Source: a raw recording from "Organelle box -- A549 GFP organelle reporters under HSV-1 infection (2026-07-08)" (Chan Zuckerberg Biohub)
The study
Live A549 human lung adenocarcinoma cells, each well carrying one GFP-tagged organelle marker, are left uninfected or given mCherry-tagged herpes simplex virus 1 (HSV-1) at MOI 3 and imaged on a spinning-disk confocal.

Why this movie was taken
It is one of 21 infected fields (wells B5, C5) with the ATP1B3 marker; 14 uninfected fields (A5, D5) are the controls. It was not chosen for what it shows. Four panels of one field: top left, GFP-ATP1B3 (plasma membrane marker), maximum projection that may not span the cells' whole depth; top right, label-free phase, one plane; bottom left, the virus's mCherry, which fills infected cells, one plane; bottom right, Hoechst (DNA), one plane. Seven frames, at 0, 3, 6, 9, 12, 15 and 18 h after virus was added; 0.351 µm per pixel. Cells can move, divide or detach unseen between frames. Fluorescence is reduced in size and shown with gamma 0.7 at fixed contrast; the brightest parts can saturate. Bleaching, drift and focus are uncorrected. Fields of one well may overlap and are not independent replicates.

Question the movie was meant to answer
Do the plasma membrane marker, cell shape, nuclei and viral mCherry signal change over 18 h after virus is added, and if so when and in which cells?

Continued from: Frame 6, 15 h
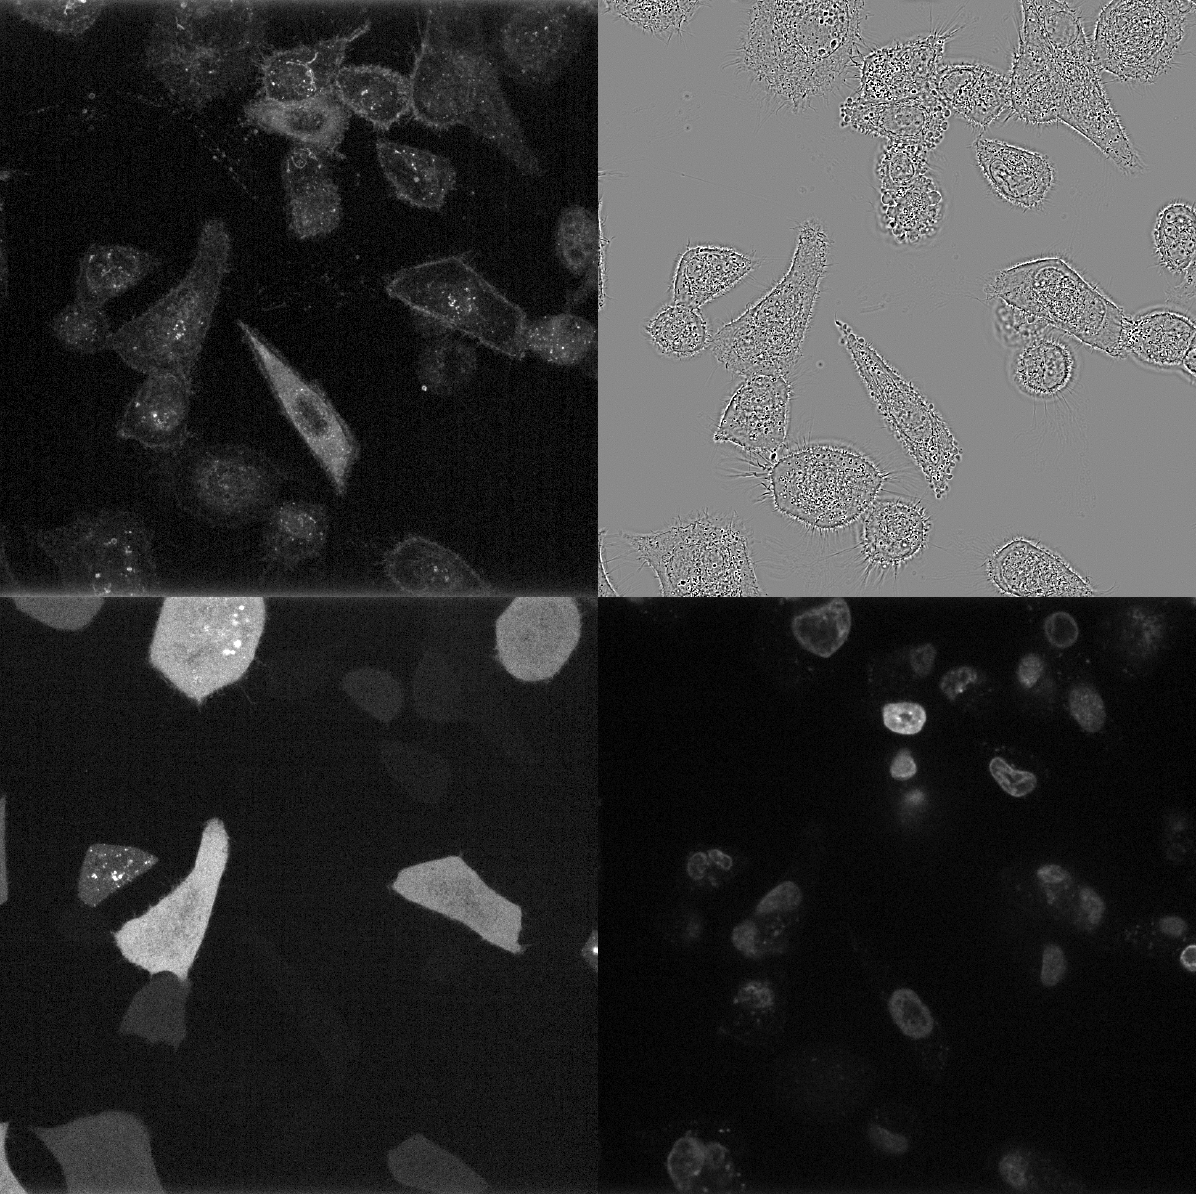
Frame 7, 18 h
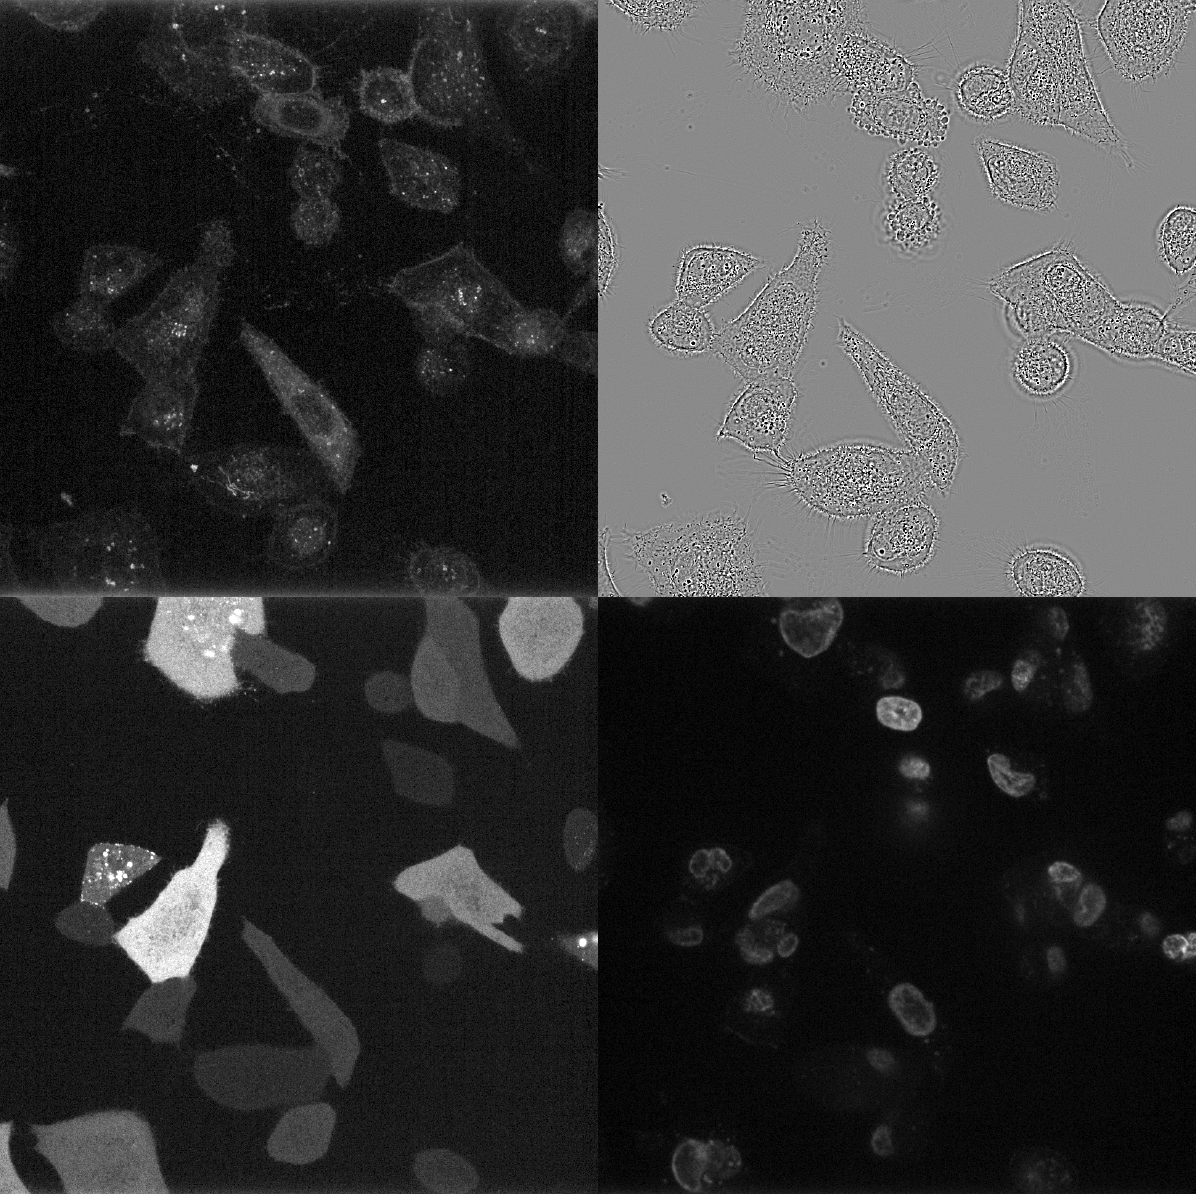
Viral expression has now reached about two thirds of the cell area, still in separate onsets rather than through newly visible fusion: the spindle cell, the binucleate cell with its rounded neighbour and several upper cells gain clear mCherry, with steps in level at their contacts. The binucleate pair retracted before the reporter rose, so its earlier lack of mCherry did not mean it was uninfected; retraction may have been an early infection effect. The binucleate cell has stretched back into contact with the spindle, although it covers little more ground than when round.

The blebbing chain remnants stay mCherry-negative with small or blurred nuclei, perhaps dying before reporter accumulated, from infection or stress; the chain's upper cell is also negative but keeps a full-sized nucleus.

ATP1B3 goes on dimming in the spindle as mCherry rises, but the mCherry-negative chain cells dim too. Uninfected cells hold their ATP1B3 nearly constant over these hours, so bleaching is a weak explanation; reduced synthesis under host shutoff plus turnover fits, with reporter a late sign of it. Curved ATP1B3 structures now accompany reporter onset in the binucleate cell, while other positive cells carry scattered puncta or clusters.

mCherry compartments look larger in the punctate cells, probably by continued delivery or fusion, though brightening and saturation also widen them. The chain-end cell now shows two distinct nuclei within one mCherry-filled outline, making it a second candidate multinucleate cell beside the elongated body.

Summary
HSV-1 expresses and replicates its genome in the nucleus and repurposes the host's cytoskeleton and membranes. From 0 to 3 h the A549 cells were spread and remodelling their contacts, and ATP1B3, the Na⁺/K⁺-ATPase β3 subunit, outlined edges and protrusions. By 6 h several cells had rounded on retraction fibres, with only a trace of mCherry in one chain-end cell. At 9 h five cells were clearly positive; these brightened while new cells turned positive, so detectable mCherry covered about 17, 33, 47 and 67% of cell area at 9, 12, 15 and 18 h. Signal usually changed sharply at contacts, so neighbours began at different times, as known for HSV-1 (PMC5671993). Several cells re-spread while expressing mCherry, so rounding was not a one-way path. ATP1B3 per cell area fell by about three quarters from 3 to 18 h, in reporter-negative cells too, and what remained shifted from fine edges to internal lines from 9 h, then mainly clusters and puncta. Hoechst moved to the rim of some nuclei, consistent with replication compartments displacing chromatin.

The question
All four signals change, at different times. Shape and ATP1B3 change first: by 6 h cells retract and the marker dims more than in controls, mostly in cells without detectable mCherry. mCherry follows, as a trace in one cell at 6 h and in most cells by 18 h. In two usable uninfected fields, one from each control well, cells spread to fill the gaps, nuclei became more numerous, mCherry stayed at background and ATP1B3 fell only 10-20% after 3 h, without coarse clusters. An infected field of the same well and one of the other infected well repeated the ATP1B3 loss and clustering. The retraction and ATP1B3 loss therefore go with infection and not with imaging alone; host shutoff, which lowers many host proteins late in infection (PMC7539533), may contribute, but the mechanism is not shown. Some positive nuclei become rim-weighted, from 12 h and most clearly by 15-18 h. General Hoechst dimming also occurs in controls and is not interpretable. Three-hour gaps prevent exact timing in single cells.

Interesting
1. Two mCherry-filled bodies hold more than one nucleus where separate cells had been: the chain-end cell from 6 h and the elongated body from 9 h. They may be early syncytia formed by viral glycoproteins. Confidence is moderate for the elongated body and low for the other, because lobed nuclei, pre-existing multinucleation or overlap are possible. Imaging every few minutes, mixed cytoplasmic dyes and fusion inhibition would test this.

2. mCherry collects in puncta in two cells by 15-18 h, one very bright and one dimmer, yet not in the equally bright elongated body. This could be autophagic or lysosomal delivery, or aggregation. The puncta are certain; their identity is not. LysoTracker, LC3 and bafilomycin would discriminate.

3. The chain cells, with the brightest Hoechst, retracted, mostly blebbed and stayed mCherry-negative to 18 h, while strongly positive cells remained spread. Dye toxicity, or death before reporter accumulation, could explain this. Brightly stained cells in control fields stayed spread, though they were somewhat less bright than the brightest here. Confidence is low, with so few cells. Test by varying Hoechst and light dose, adding a death dye and staining for ICP4, an immediate-early viral protein.

